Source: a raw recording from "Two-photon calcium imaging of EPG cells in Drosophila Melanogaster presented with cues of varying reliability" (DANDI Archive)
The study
The authors image EPG neurons, the head-direction (compass) cells of the Drosophila central complex, while flies get a visual stripe and/or wind as direction cues. They ask how cue reliability shapes the head-direction signal, and how cues are combined and learned.

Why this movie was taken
It is one of many recordings across flies and cue blocks; nobody chose it for what it shows. A head-fixed adult female (fly 33, 60D05/GCaMP7f) walks on an air-supported ball. Wind is the only direction cue, in closed loop (it moves with the fly's own turns), after a block pairing stripe and wind. GCaMP7f brightens with calcium, a proxy for activity. The protocerebral bridge runs across the frame; each half maps the full circle of directions. Top: fluorescence, mean of 12 planes. Bottom: rise above each pixel's 20th percentile in this clip, where leftover brain movement also shows. The clip lasts 59.49 s in 183 frames, about 0.33 s apart, each averaging three volumes. It is the stretch with most turning among three random ones. In-plane motion was corrected; the view is rotated, possibly mirrored; scale unknown. Cumulative heading, sampled every 1.5 s, stays between about -58 and +43 degrees.

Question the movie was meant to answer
Where along the bridge is EPG activity, and does its position or strength change with the fly's heading when wind is the only cue?

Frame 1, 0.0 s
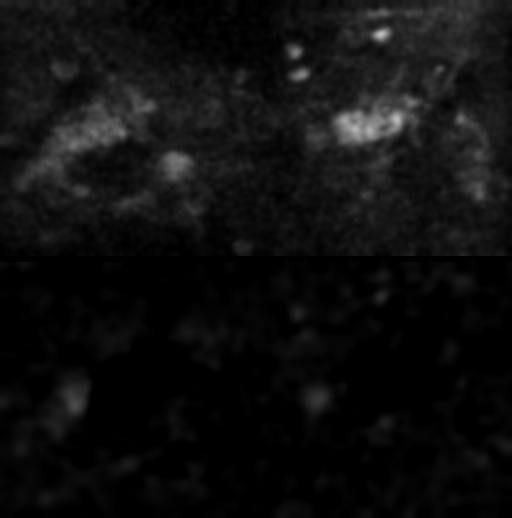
The fly's compass consists of EPG neurons, each with dendrites in one wedge of the ellipsoid body and an axon in one glomerulus of the protocerebral bridge. In other work, mutual excitation and broad inhibition hold their activity to a single bump on the ring. The bridge carries it as two copies, one per half, that shift in the same direction along the bridge as the fly turns. Self-motion signals move the bump, while cue inputs, through plastic inhibitory synapses, anchor it. Wind, sensed by the antennae, is now the only external direction cue, so the experiment probes whether it can position and strengthen the bump after training with a stripe.

At this moment the compass shows modest activity in both halves. Calcium is raised in a lateral-to-middle part of one half and near the midline in the other, an offset that fits paired copies of one bump. The brightest bridge segment shows almost no rise, so it is near its own low level for this clip; GCaMP7f expression, resting calcium or persistent activity could explain its brightness. The compact round spots away from the bridge are probably cell bodies or neurites. One frame cannot link either position to heading.

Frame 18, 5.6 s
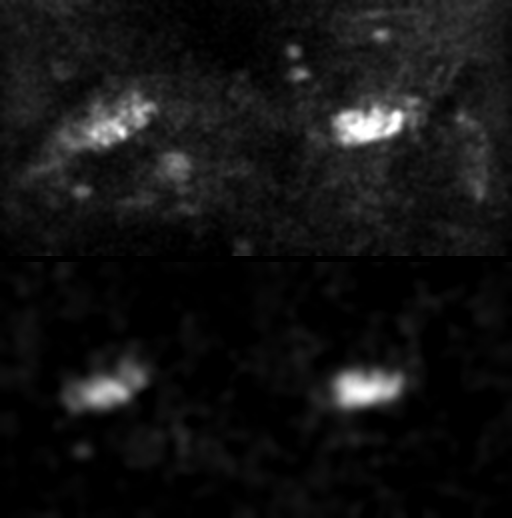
The compass holds a weak, nearly stationary state for about 4.6 s, then within the next second both copies of its bump strengthen sharply. In one half, raised calcium extends from its lateral-to-middle site toward the midline; in the other it moves away from the midline into the segment that was bright but near its own low level. Both copies therefore shift the same way along the bridge, as expected for one bump moving on the ring, and the bright segment proves to be responsive bridge tissue.

Paired, local rises argue against brain movement as the main cause, especially as several spots away from the bridge dim slightly. The fly's turning fits this sequence: heading stays within 3 degrees until 4.5 s, then changes by 31 degrees before the 6.0 s sample, so the surge falls within the first real turn. In other work, forward walking raises the EPG bump and self-motion input rotates it (PMC5440168). Wind swings with the fly during the same turn, so it could also contribute to the shift and the strengthening.

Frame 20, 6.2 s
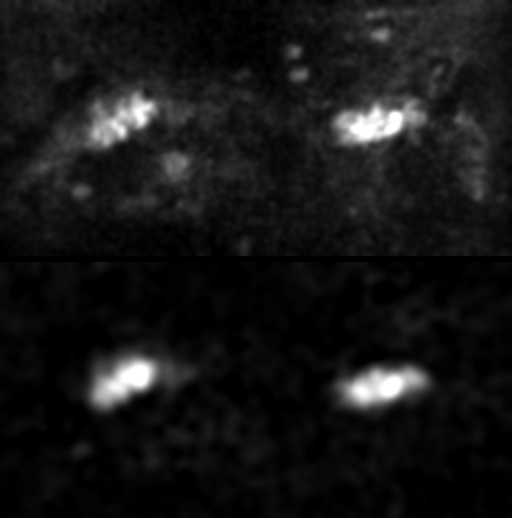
The compass bump is now travelling as well as strengthening: the EPG neurons at its leading edge gain calcium while those at its trailing edge lose it, in both halves of the bridge. In one half the lateral end fades by 5.9 s as the peak jumps toward the midline, with faint activity ahead of it by 6.2 s. In the other half, the midline-facing end weakens and the peak moves outward more gradually. This loss behind the bump is better evidence for translation than the earlier extension, which growth alone might explain. GCaMP7f decays slowly, so the underlying activity may lead the calcium image.

The fly is turning as this happens: heading has reached -34 degrees by the 6.0 s sample, so this direction along the bridge goes with falling heading values. In other work, PEN neurons carrying angular velocity excite EPG neurons displaced to one side of the bump (PMC5440168), while broad inhibition silences those left behind. Closed-loop wind rotates during the same turn, so its contribution cannot be separated here.

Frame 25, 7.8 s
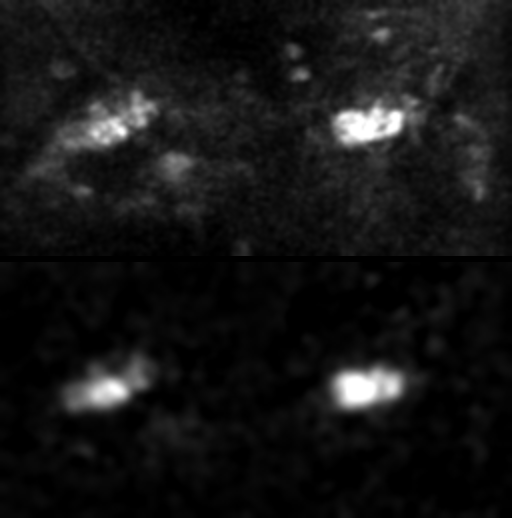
The compass bump pauses and then reverses. From 6.2 to 7.2 s both copies keep almost the same peak positions, although the copy in one half still loses calcium at its midline-facing end. Within the next 0.6 s, EPG axons at that end regain calcium and become the peak while the outer end fades. In the other half, calcium drops near the midline and rises laterally. The two copies have again moved the same way along the bridge, now opposite to the earlier shift, while the round spots away from the bridge stay put, so brain movement is an unlikely cause.

The fly has turned back: heading goes from -34 degrees at 6.0 s to -13 degrees at 7.5 s, so the bump reverses with the heading. The opposite set of PEN neurons probably pushes it; closed-loop wind returning toward its earlier direction could also pull it. One copy ends brighter than the other, which may reflect differences in GCaMP7f expression between glomeruli, so the bump's overall strength has not clearly changed.

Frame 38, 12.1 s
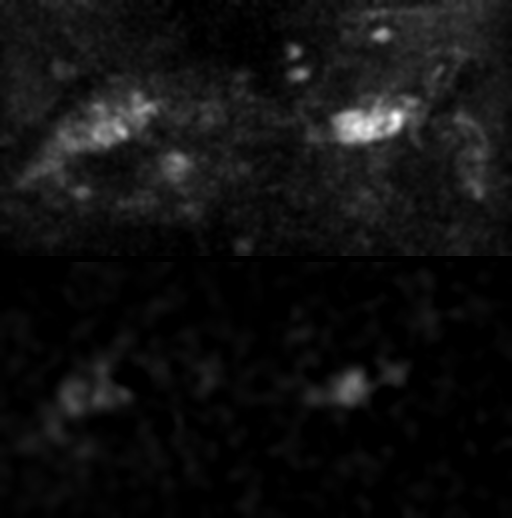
The compass bump loses strength over about 2 s without leaving the middle of either half. EPG axons stay strongly active until about 10.5 s, then both copies fade together to roughly half that level by 12.1 s. Around 9.2 s both copies lean in the direction of the first shift, and by 10.1 s they have swung the opposite way, with axons closest to the midline active in one half. What remains at 12.1 s is broader than the pair seen at the start: in one half it reaches from the lateral site toward the midline, and in the other from the midline-facing end outward.

Heading falls from -16 to -30 degrees between 9.0 and 10.5 s, then changes only 3 degrees by 12.0 s, so drive to the ring dropped as the fly stopped turning. It probably slowed or stopped walking too, though walking speed is not reported; a weaker wind input is an alternative. The swing at 10.1 s is not matched by the coarse heading samples, and may reflect a quick turn between them. The round spots remain bright, so loss of focus is an unlikely cause. The fade lasts longer than GCaMP7f decay alone would probably take, so firing likely declined gradually.

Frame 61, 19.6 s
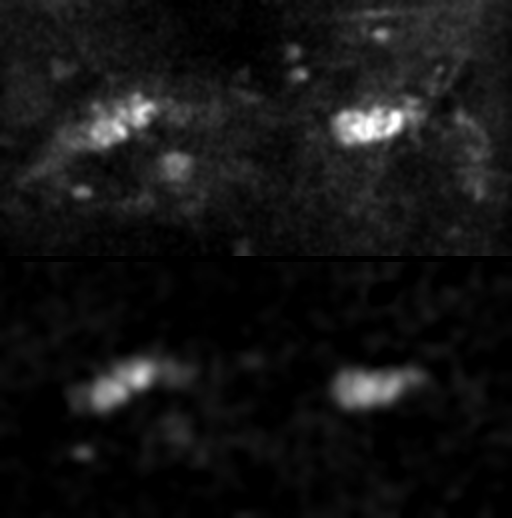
The EPG compass quietens but keeps a weak bump, then reactivates where that bump lay. After a brief partial recovery near 14.7 s, almost no rise is seen at 17.0 s above the 20th-percentile baseline, but that baseline already contains activity. Against the lowest level each glomerulus has shown since the clip began, EPG axons still hold roughly a third of their strong-state rise, and their arrangement differs from the start: activity lies nearer the midline in one half and farther outward in the other, while the first lateral site has emptied.

Heading stays within 1 degree of -33 from 12.0 to 18.0 s, so the ring probably holds its heading estimate while the fly is not turning. The persistent activity lies on the side expected for negative headings, which a uniform change in focus or expression would not explain.

Calcium rises from 19.3 s, and by 19.6 s both copies are strongly active with little change in their centres, so this begins as growth in place. Renewed walking or arousal probably supplies the drive; changing wind remains possible. One small spot off the bridge stays raised throughout, so its signal does not follow the bump.

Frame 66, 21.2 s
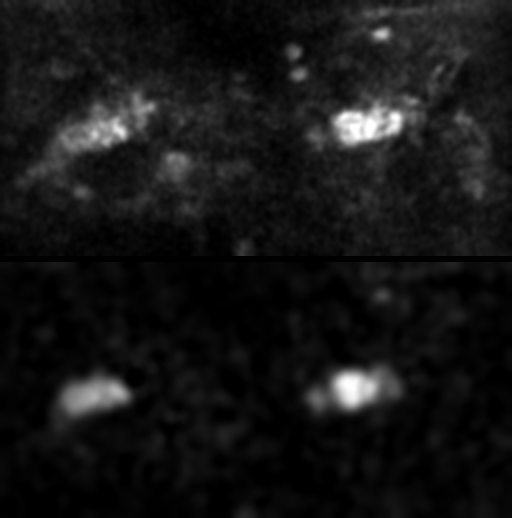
The EPG bump completes its outward trip and then swings back quickly, staying active throughout. Until 20.3 s, calcium builds toward the midline in one half and spreads outward in the other, moving the bump farther in the first-surge direction. At 20.6 s both copies are broader, with faint tails ahead. By 20.9 s, activity has jumped laterally in the first half and toward the midline in the second, and by 21.2 s the glomeruli left behind in the first half show almost no rise, while a new weak site appears closest to the midline in the second.

The swing back falls within a large turn: heading goes from -28 degrees at 19.5 s to +19 degrees at 21.0 s, the sign that earlier went with this direction. PEN drive probably displaces the bump while inhibition silences the cells it left; the closed-loop wind could contribute. The outward trip before it is not resolved by samples 1.5 s apart. The broadening may be movement blurred by frame averaging and slow GCaMP7f decay, rather than greater directional uncertainty. The off-bridge spot that had stayed raised now fades while the bump remains strong, further evidence that it is not coupled to the bump.

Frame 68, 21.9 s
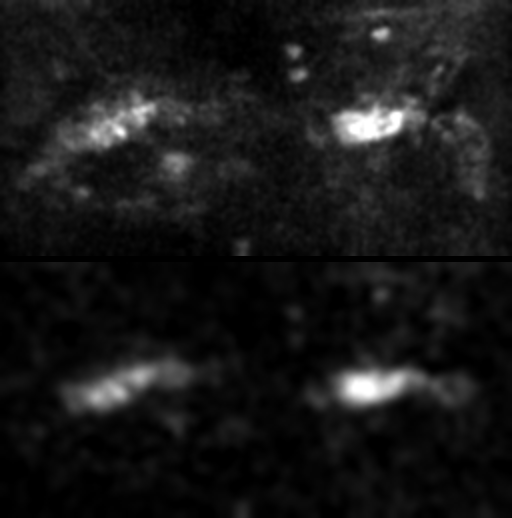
The EPG bump turns round again, and its copies now spread back in the direction of the first surge. At 21.6 s EPG axons on the outer side of the bump in one half are already regaining calcium, while the other copy has barely moved. By 21.9 s both are elongated: the first reaches outward with a faint tail into more lateral glomeruli, and the other extends toward the midline while its lateral end dims. The brightest part of the first copy stays nearly in place, so this looks like the start of a shift, not a completed jump.

Heading moves the matching way, but only from +19 degrees at 21.0 s to +12 degrees at 22.5 s, a small net counter-turn for so broad a spread. A larger brief turn between samples, with PEN input driving the bump, is the probable cause; returning closed-loop wind is an alternative. As at 20.6 s, the bump broadens as its direction changes, consistent with slow GCaMP7f decay trailing a moving bump. The faint tails need caution: spots off the bridge also brighten slightly, so a small focus change may add to them, though it would not easily explain the lateral loss.

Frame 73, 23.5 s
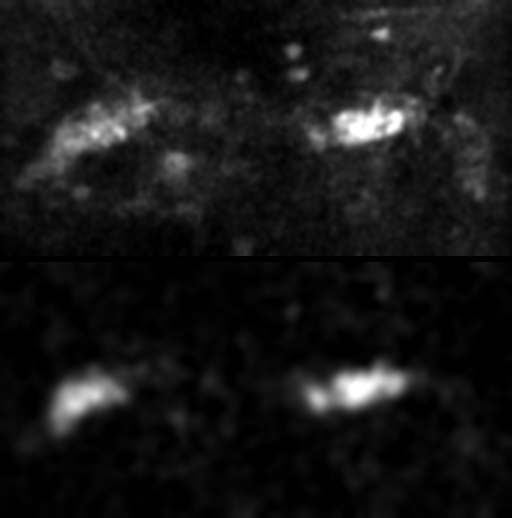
The compass bump first completes a brief shift in the first-surge direction, then moves the opposite way. At 22.2 s the faint tails contract, but EPG axons at the midline-facing end of one half reach their brightest level of this excursion and become the peak, while the other copy loses calcium near the midline and holds its outer side. The excursion lasts under a second.

From 22.6 s the bump comes back. In the first half, axons at the midline-facing end lose calcium while lateral ones gain it; in the other, a weak site nearest the midline strengthens into a distinct peak by 23.2–23.5 s. It is probably a separate glomerulus being recruited, since the main active region there stays bright beside it.

This takes roughly 0.6–0.9 s, slower than the jump at 20.9 s, and strength changes little. Heading rises from +12 degrees at 22.5 s to +37 degrees at 24.0 s, about half the turn recorded around that earlier jump, so a gentler turn in the same direction explains it. PEN drive or the shifting wind could move the bump. Off-bridge spots fade meanwhile, so a focus change is a poor explanation for the paired gains.

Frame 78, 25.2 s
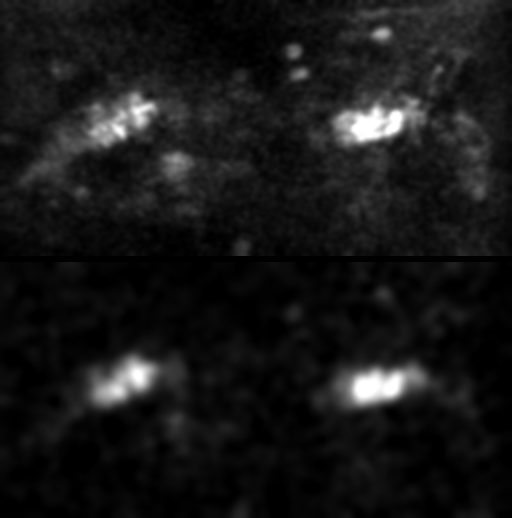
The EPG bump reverses again, moving in the direction of the first surge over about a second. From 24.2 s, axons nearer the midline gain calcium in one half while lateral ones lose it. A second active site appears beside the first by 24.5 s and becomes the peak by 25.2 s, like activity handed from one glomerulus to its neighbour. In the other half, the peak nearest the midline fades over the same second and activity edges outward, so its loss there supports the idea of a separately recruited glomerulus.

Both copies weaken at 23.9 s, before this travel, and are bright and compact again by 25.2 s. Brief brain movement may add to that dip, since faint rises appear elsewhere along the bridge and a dark patch opens beside one copy. The paired, progressive shift that follows is harder to explain that way. It matches a large counter-turn: heading drops by 49 degrees between the 24.0 and 25.5 s samples. PEN input opposite to that of the last swing probably drives it; rotating wind could also contribute.

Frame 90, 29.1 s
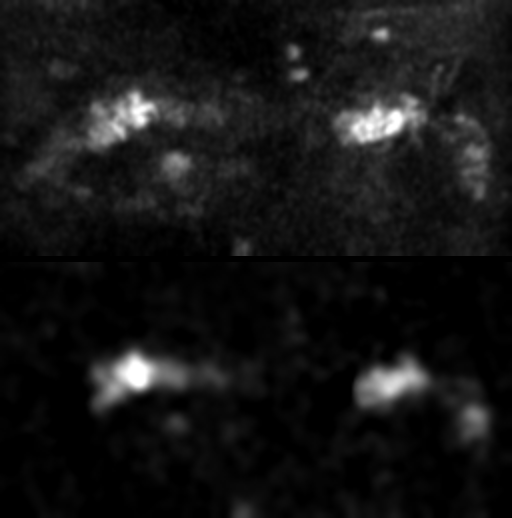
The EPG bump wavers around one heading estimate, then makes a larger shift in the direction of the first surge. At 25.8 s both copies put out weak tails, one toward the midline and the other laterally, but by 27.1–27.8 s these retract and activity settles back the opposite way.

The shift that lasts comes next. By 28.4 s the peak in one half has moved toward the midline, and by 29.1 s its lateral side has dimmed while a tail reaches neighbouring glomeruli. In the other half, axons at the midline-facing end lose calcium and a distinct far-lateral site brightens. The weaker stretch before that site may be a glomerulus with little GCaMP7f, so this need not be a second bump.

Heading follows the same pattern, -12 degrees at 25.5 s, -3 at 27.0 s, then -51 at 28.5 s, the most negative so far. A small return and then a large turn therefore accompany the two shifts, with PEN drive or rotating wind responsible. The off-bridge spots fade as the lateral site rises; brain movement could exaggerate these changes, but would not readily produce the matched shift in both halves.

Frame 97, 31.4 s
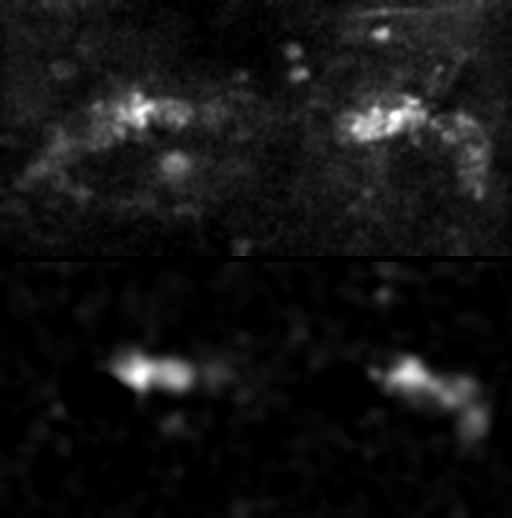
The EPG bump keeps moving in the direction of the first surge, but as a slow creep over about 2 s. In one half, lateral axons lose most of their rise by about 30.1 s, and the glomerulus on the midline side of the peak then becomes nearly as bright as the peak. In the other half, the midline-facing end empties over the same period while the weak stretch before the far-lateral site fills in, joining the two. That stretch is therefore responsive, and its earlier gap probably reflected low activity as well as any low GCaMP7f.

The fly has nearly finished its turn: heading goes from -51 degrees at 28.5 s to -56 at 30.0 s and -57 at 31.5 s. The creep is thus mostly settling after the turn, with cells behind the bump falling to about their lowest level so far as inhibition and slow GCaMP7f decay clear them; wind held at its new direction could also pull the bump. The far-lateral site weakens somewhat rather than becoming the peak, so the bump has not moved fully onto it.

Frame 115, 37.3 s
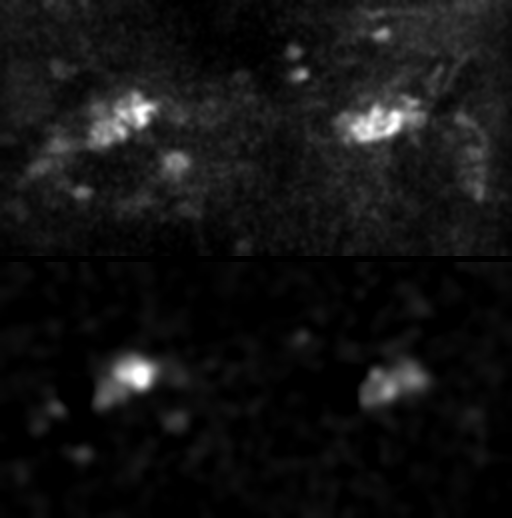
The EPG bump narrows and weakens near its furthest point in the direction of the first surge, then strengthens again. In one half, the glomerulus on the midline side of the peak fades to about a third of its earlier rise by 34.3 s, while the peak itself barely moves and keeps much of its calcium. In the other half, the far-lateral axons lose calcium more slowly, until about 36.3 s, and the midline-facing end regains at most a trace. A faint lateral extension joins the first copy at 35.3 s, nearly vanishes, then returns by 37.3 s.

The fly is not turning for most of this time, with heading between -56 and -58 degrees from 30.0 to 36.0 s, so the loss is mainly of strength and width while the heading estimate stays near that extreme. The weak lateral gain may be slight drift. Losing one flank over 2–3 s probably reflects declining firing, not GCaMP7f decay alone. The sharp final gain comes as turning resumes, with heading at -49 degrees by 37.5 s; it is much stronger in one half, and a small focus change may contribute. Wind's role stays unresolved, since steady wind could help hold the bump there.

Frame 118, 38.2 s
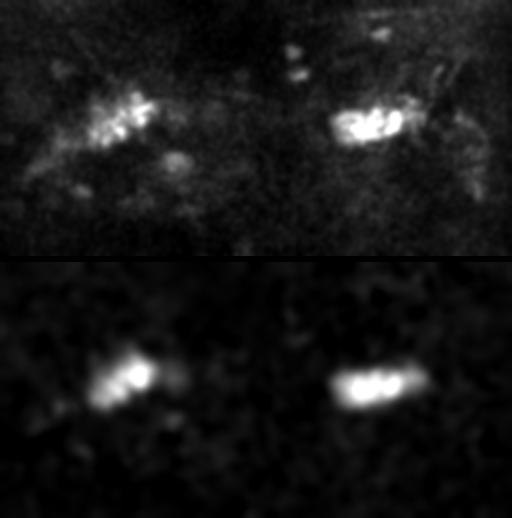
The EPG bump strengthens in both halves and widens in the direction opposite to the first surge as the fly turns back. The half that lagged catches up: its axons brighten in place through 37.6 s, then by 37.9–38.2 s those at the midline-facing end, until now at about their lowest level, become strongly active. In the other half, lateral axons gain calcium by 37.9 s while the peak keeps its place.

Neither copy has clearly lost its opposite flank, so this is growth with recruitment on one side, not yet a completed shift; slow GCaMP7f decay could hide some loss behind the bump. Heading rises from -49 degrees at 37.5 s to -27 degrees at 39.0 s, the first substantial turn after several seconds at one heading. Stronger drive to the ring and PEN input on one side would explain both changes, though changing wind could contribute. Off-bridge spots change little compared with the bump, so focus is an unlikely cause, and the imbalance between halves at 37.3 s was brief.

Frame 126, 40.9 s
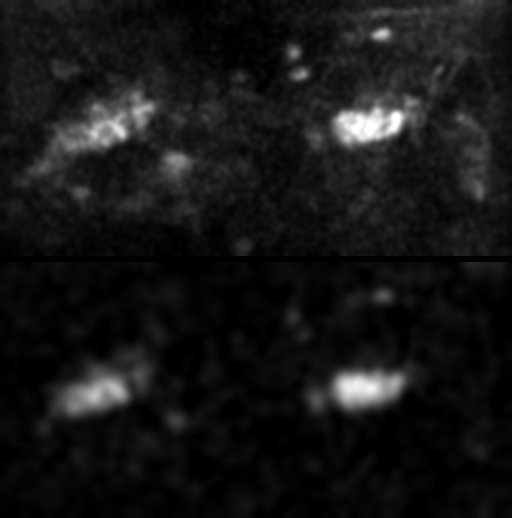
The EPG bump now completes the shift that at 38.2 s was only one-sided recruitment: the flank behind it finally loses much of its calcium. Both copies hold their place until 38.6 s. Within the next 0.6 s, axons at the midline-facing end of one half, until then its peak, dim strongly while more lateral ones brighten. In the other half the lateral end fades and the weak site nearest the midline, recruited at 23.5 s, reappears beside the main active region.

The bump then stays near this new position. Around 39.9 s the trailing flanks of both copies briefly regain calcium, then fade again by 40.9 s, perhaps a small counter-turn and return between heading samples. Heading rises from -27 degrees at 39.0 s to +12 at 40.5 s, so a fast turn accompanies the shift; PEN drive ahead and inhibition behind are the likely mechanism, and rotating wind could contribute.

Both copies are weaker than at 38.2 s, more so in the half whose bump moved laterally, where lower GCaMP7f expression might exaggerate the loss. Slower walking could reduce drive to both. An off-bridge spot brightens meanwhile, so general signal loss is unlikely.

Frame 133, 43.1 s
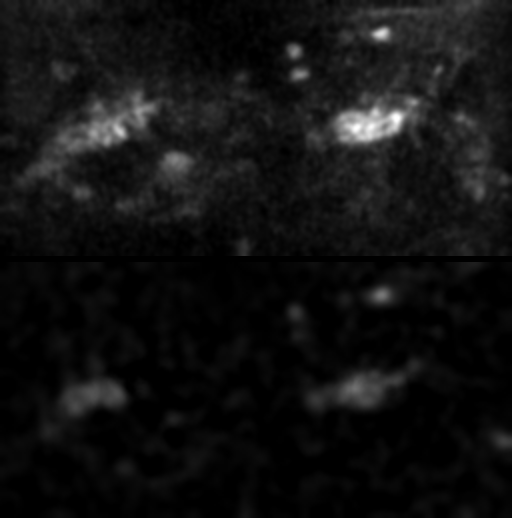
The EPG bump makes a short excursion in the direction of the first surge, then collapses in both halves. It first tightens in the opposite direction, with the site nearest the midline brightest at 41.2 s. By 41.8 s that site has dimmed while the lateral side of the same copy regains calcium, and the other copy's peak moves toward the midline. Heading drifts the matching way, but only from +12 degrees at 40.5 s to +6 at 42.0 s, so a small counter-turn with PEN drive is likely; rotating wind could also contribute.

Calcium then falls together in both copies, to about two-thirds of its 41.8 s level by 43.1 s. As it fades, activity slips back: the midline-facing end of one copy loses its lead and the midline site of the other has returned, near the 40.9 s arrangement. The fly nearly stops turning, with heading +2 by 43.5 s, and probably slowed too, withdrawing drive while the heading estimate persisted. The time course resembles the fade before 12.1 s, so gradually declining firing with slow GCaMP7f decay again fits. Off-bridge spots brighten and tissue beyond one half changes, so brain movement may exaggerate the loss, but less readily explains the matched return.

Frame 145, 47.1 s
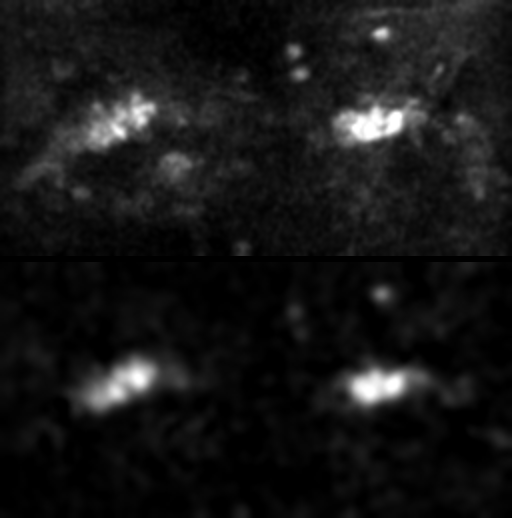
The EPG compass falls quiet but keeps its bump, then reactivates and swings both ways. At 43.8–45.1 s little rise remains above the 20th-percentile baseline, yet weak calcium sits at the lateral site in one half and at the midline-facing end of the other, close to the 43.1 s arrangement; relative to their lowest earlier levels, EPG axons hold about two-fifths of their strong-state signal. Heading is +2 degrees at both 43.5 and 45.0 s, so the ring probably preserves its heading estimate while the fly is not turning.

Axons surge in both halves by 46.1–46.4 s. By 46.7 s the bump leans opposite to the first surge: lateral axons lead in one half and the site nearest the midline lights up in the other. By 47.1 s it has jumped the other way, with one copy's peak toward the midline, the other's outward, and a faint leading tail on each.

Heading rises to +13 degrees at 46.5 s, matching the lean, and is back at 0 by 48.0 s, which fits the direction of the jump but not obviously its size. Renewed walking with turns probably supplies drive and PEN input, though changing wind could contribute. The off-bridge spot stays raised throughout, so a general signal change is unlikely.

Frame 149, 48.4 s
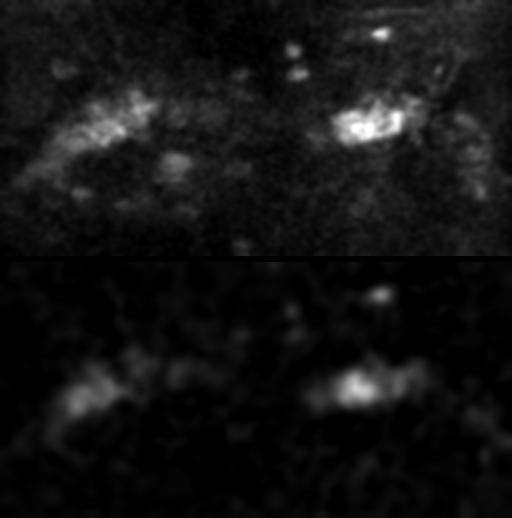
The EPG bump briefly pushes farther in the direction of the first surge, then turns back while losing strength. At 47.4 s the midline-facing peak in one half and the outer side of the other copy brighten, and they still lead at 47.7 s as strength begins to fall. By 48.0 s both copies weaken and extend the opposite way. By 48.4 s the lateral site leads in the first half, and in the second the peak has moved toward the midline, where a weak site reappears.

Weak gains at these new edges, while the rest loses calcium, argue for a real shift rather than fading in place. Faint activity left on the trailing flanks fits slow GCaMP7f decay. The recorded heading does not show a matching turn back: it goes from +13 degrees at 46.5 s to 0 at 48.0 s and -9 at 49.5 s. Either the fly turned out and back between samples, or the bump moved briefly away from the fly's heading and was corrected, by internal dynamics or by wind. Falling drive as the fly slowed would explain the weakening. The loss is greater in the half whose bump moved laterally, as at 40.9 s, which supports lower GCaMP7f expression there as a cause, without proving it.

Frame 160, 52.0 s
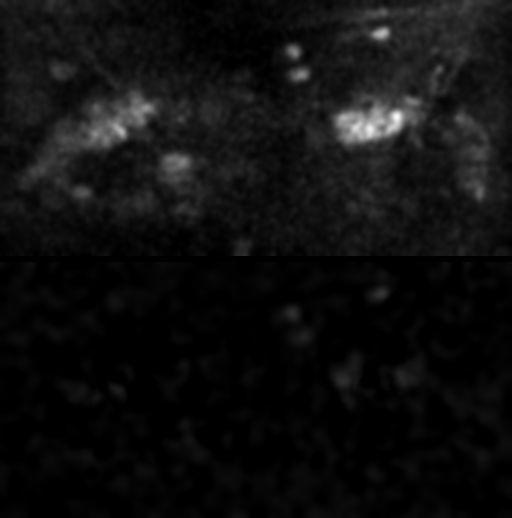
The EPG bump runs down gradually over about 4 s to a weak but persistent state. By 49.0 s calcium is well below its 47.4 s peak while keeping the last arrangement, with the lateral site leading in one half and the peak plus the weak site nearest the midline in the other. It then nearly holds until 49.7 s; EPG cells probably kept firing, although the off-bridge spot peaks in the same frame, so a focus change may contribute to the slight recovery. After a further loss, faint calcium at 51.3 s lies on the outer side of one copy and the midline side of the other, too weak to call a shift.

By 52.0 s little rise shows above the 20th-percentile baseline, mostly in one half. Relative to their lowest earlier levels, however, axons in both halves keep more than a third of their strong-state signal, with the first lateral site emptying. Heading barely changes, from -9 degrees at 49.5 s to -12 at 51.0 s, so the fly had almost stopped turning and the ring probably kept its heading estimate. Reduced walking is the likely reason for the lost drive, though weaker wind input remains possible. Glomeruli stay visible, so general loss of focus is unlikely.

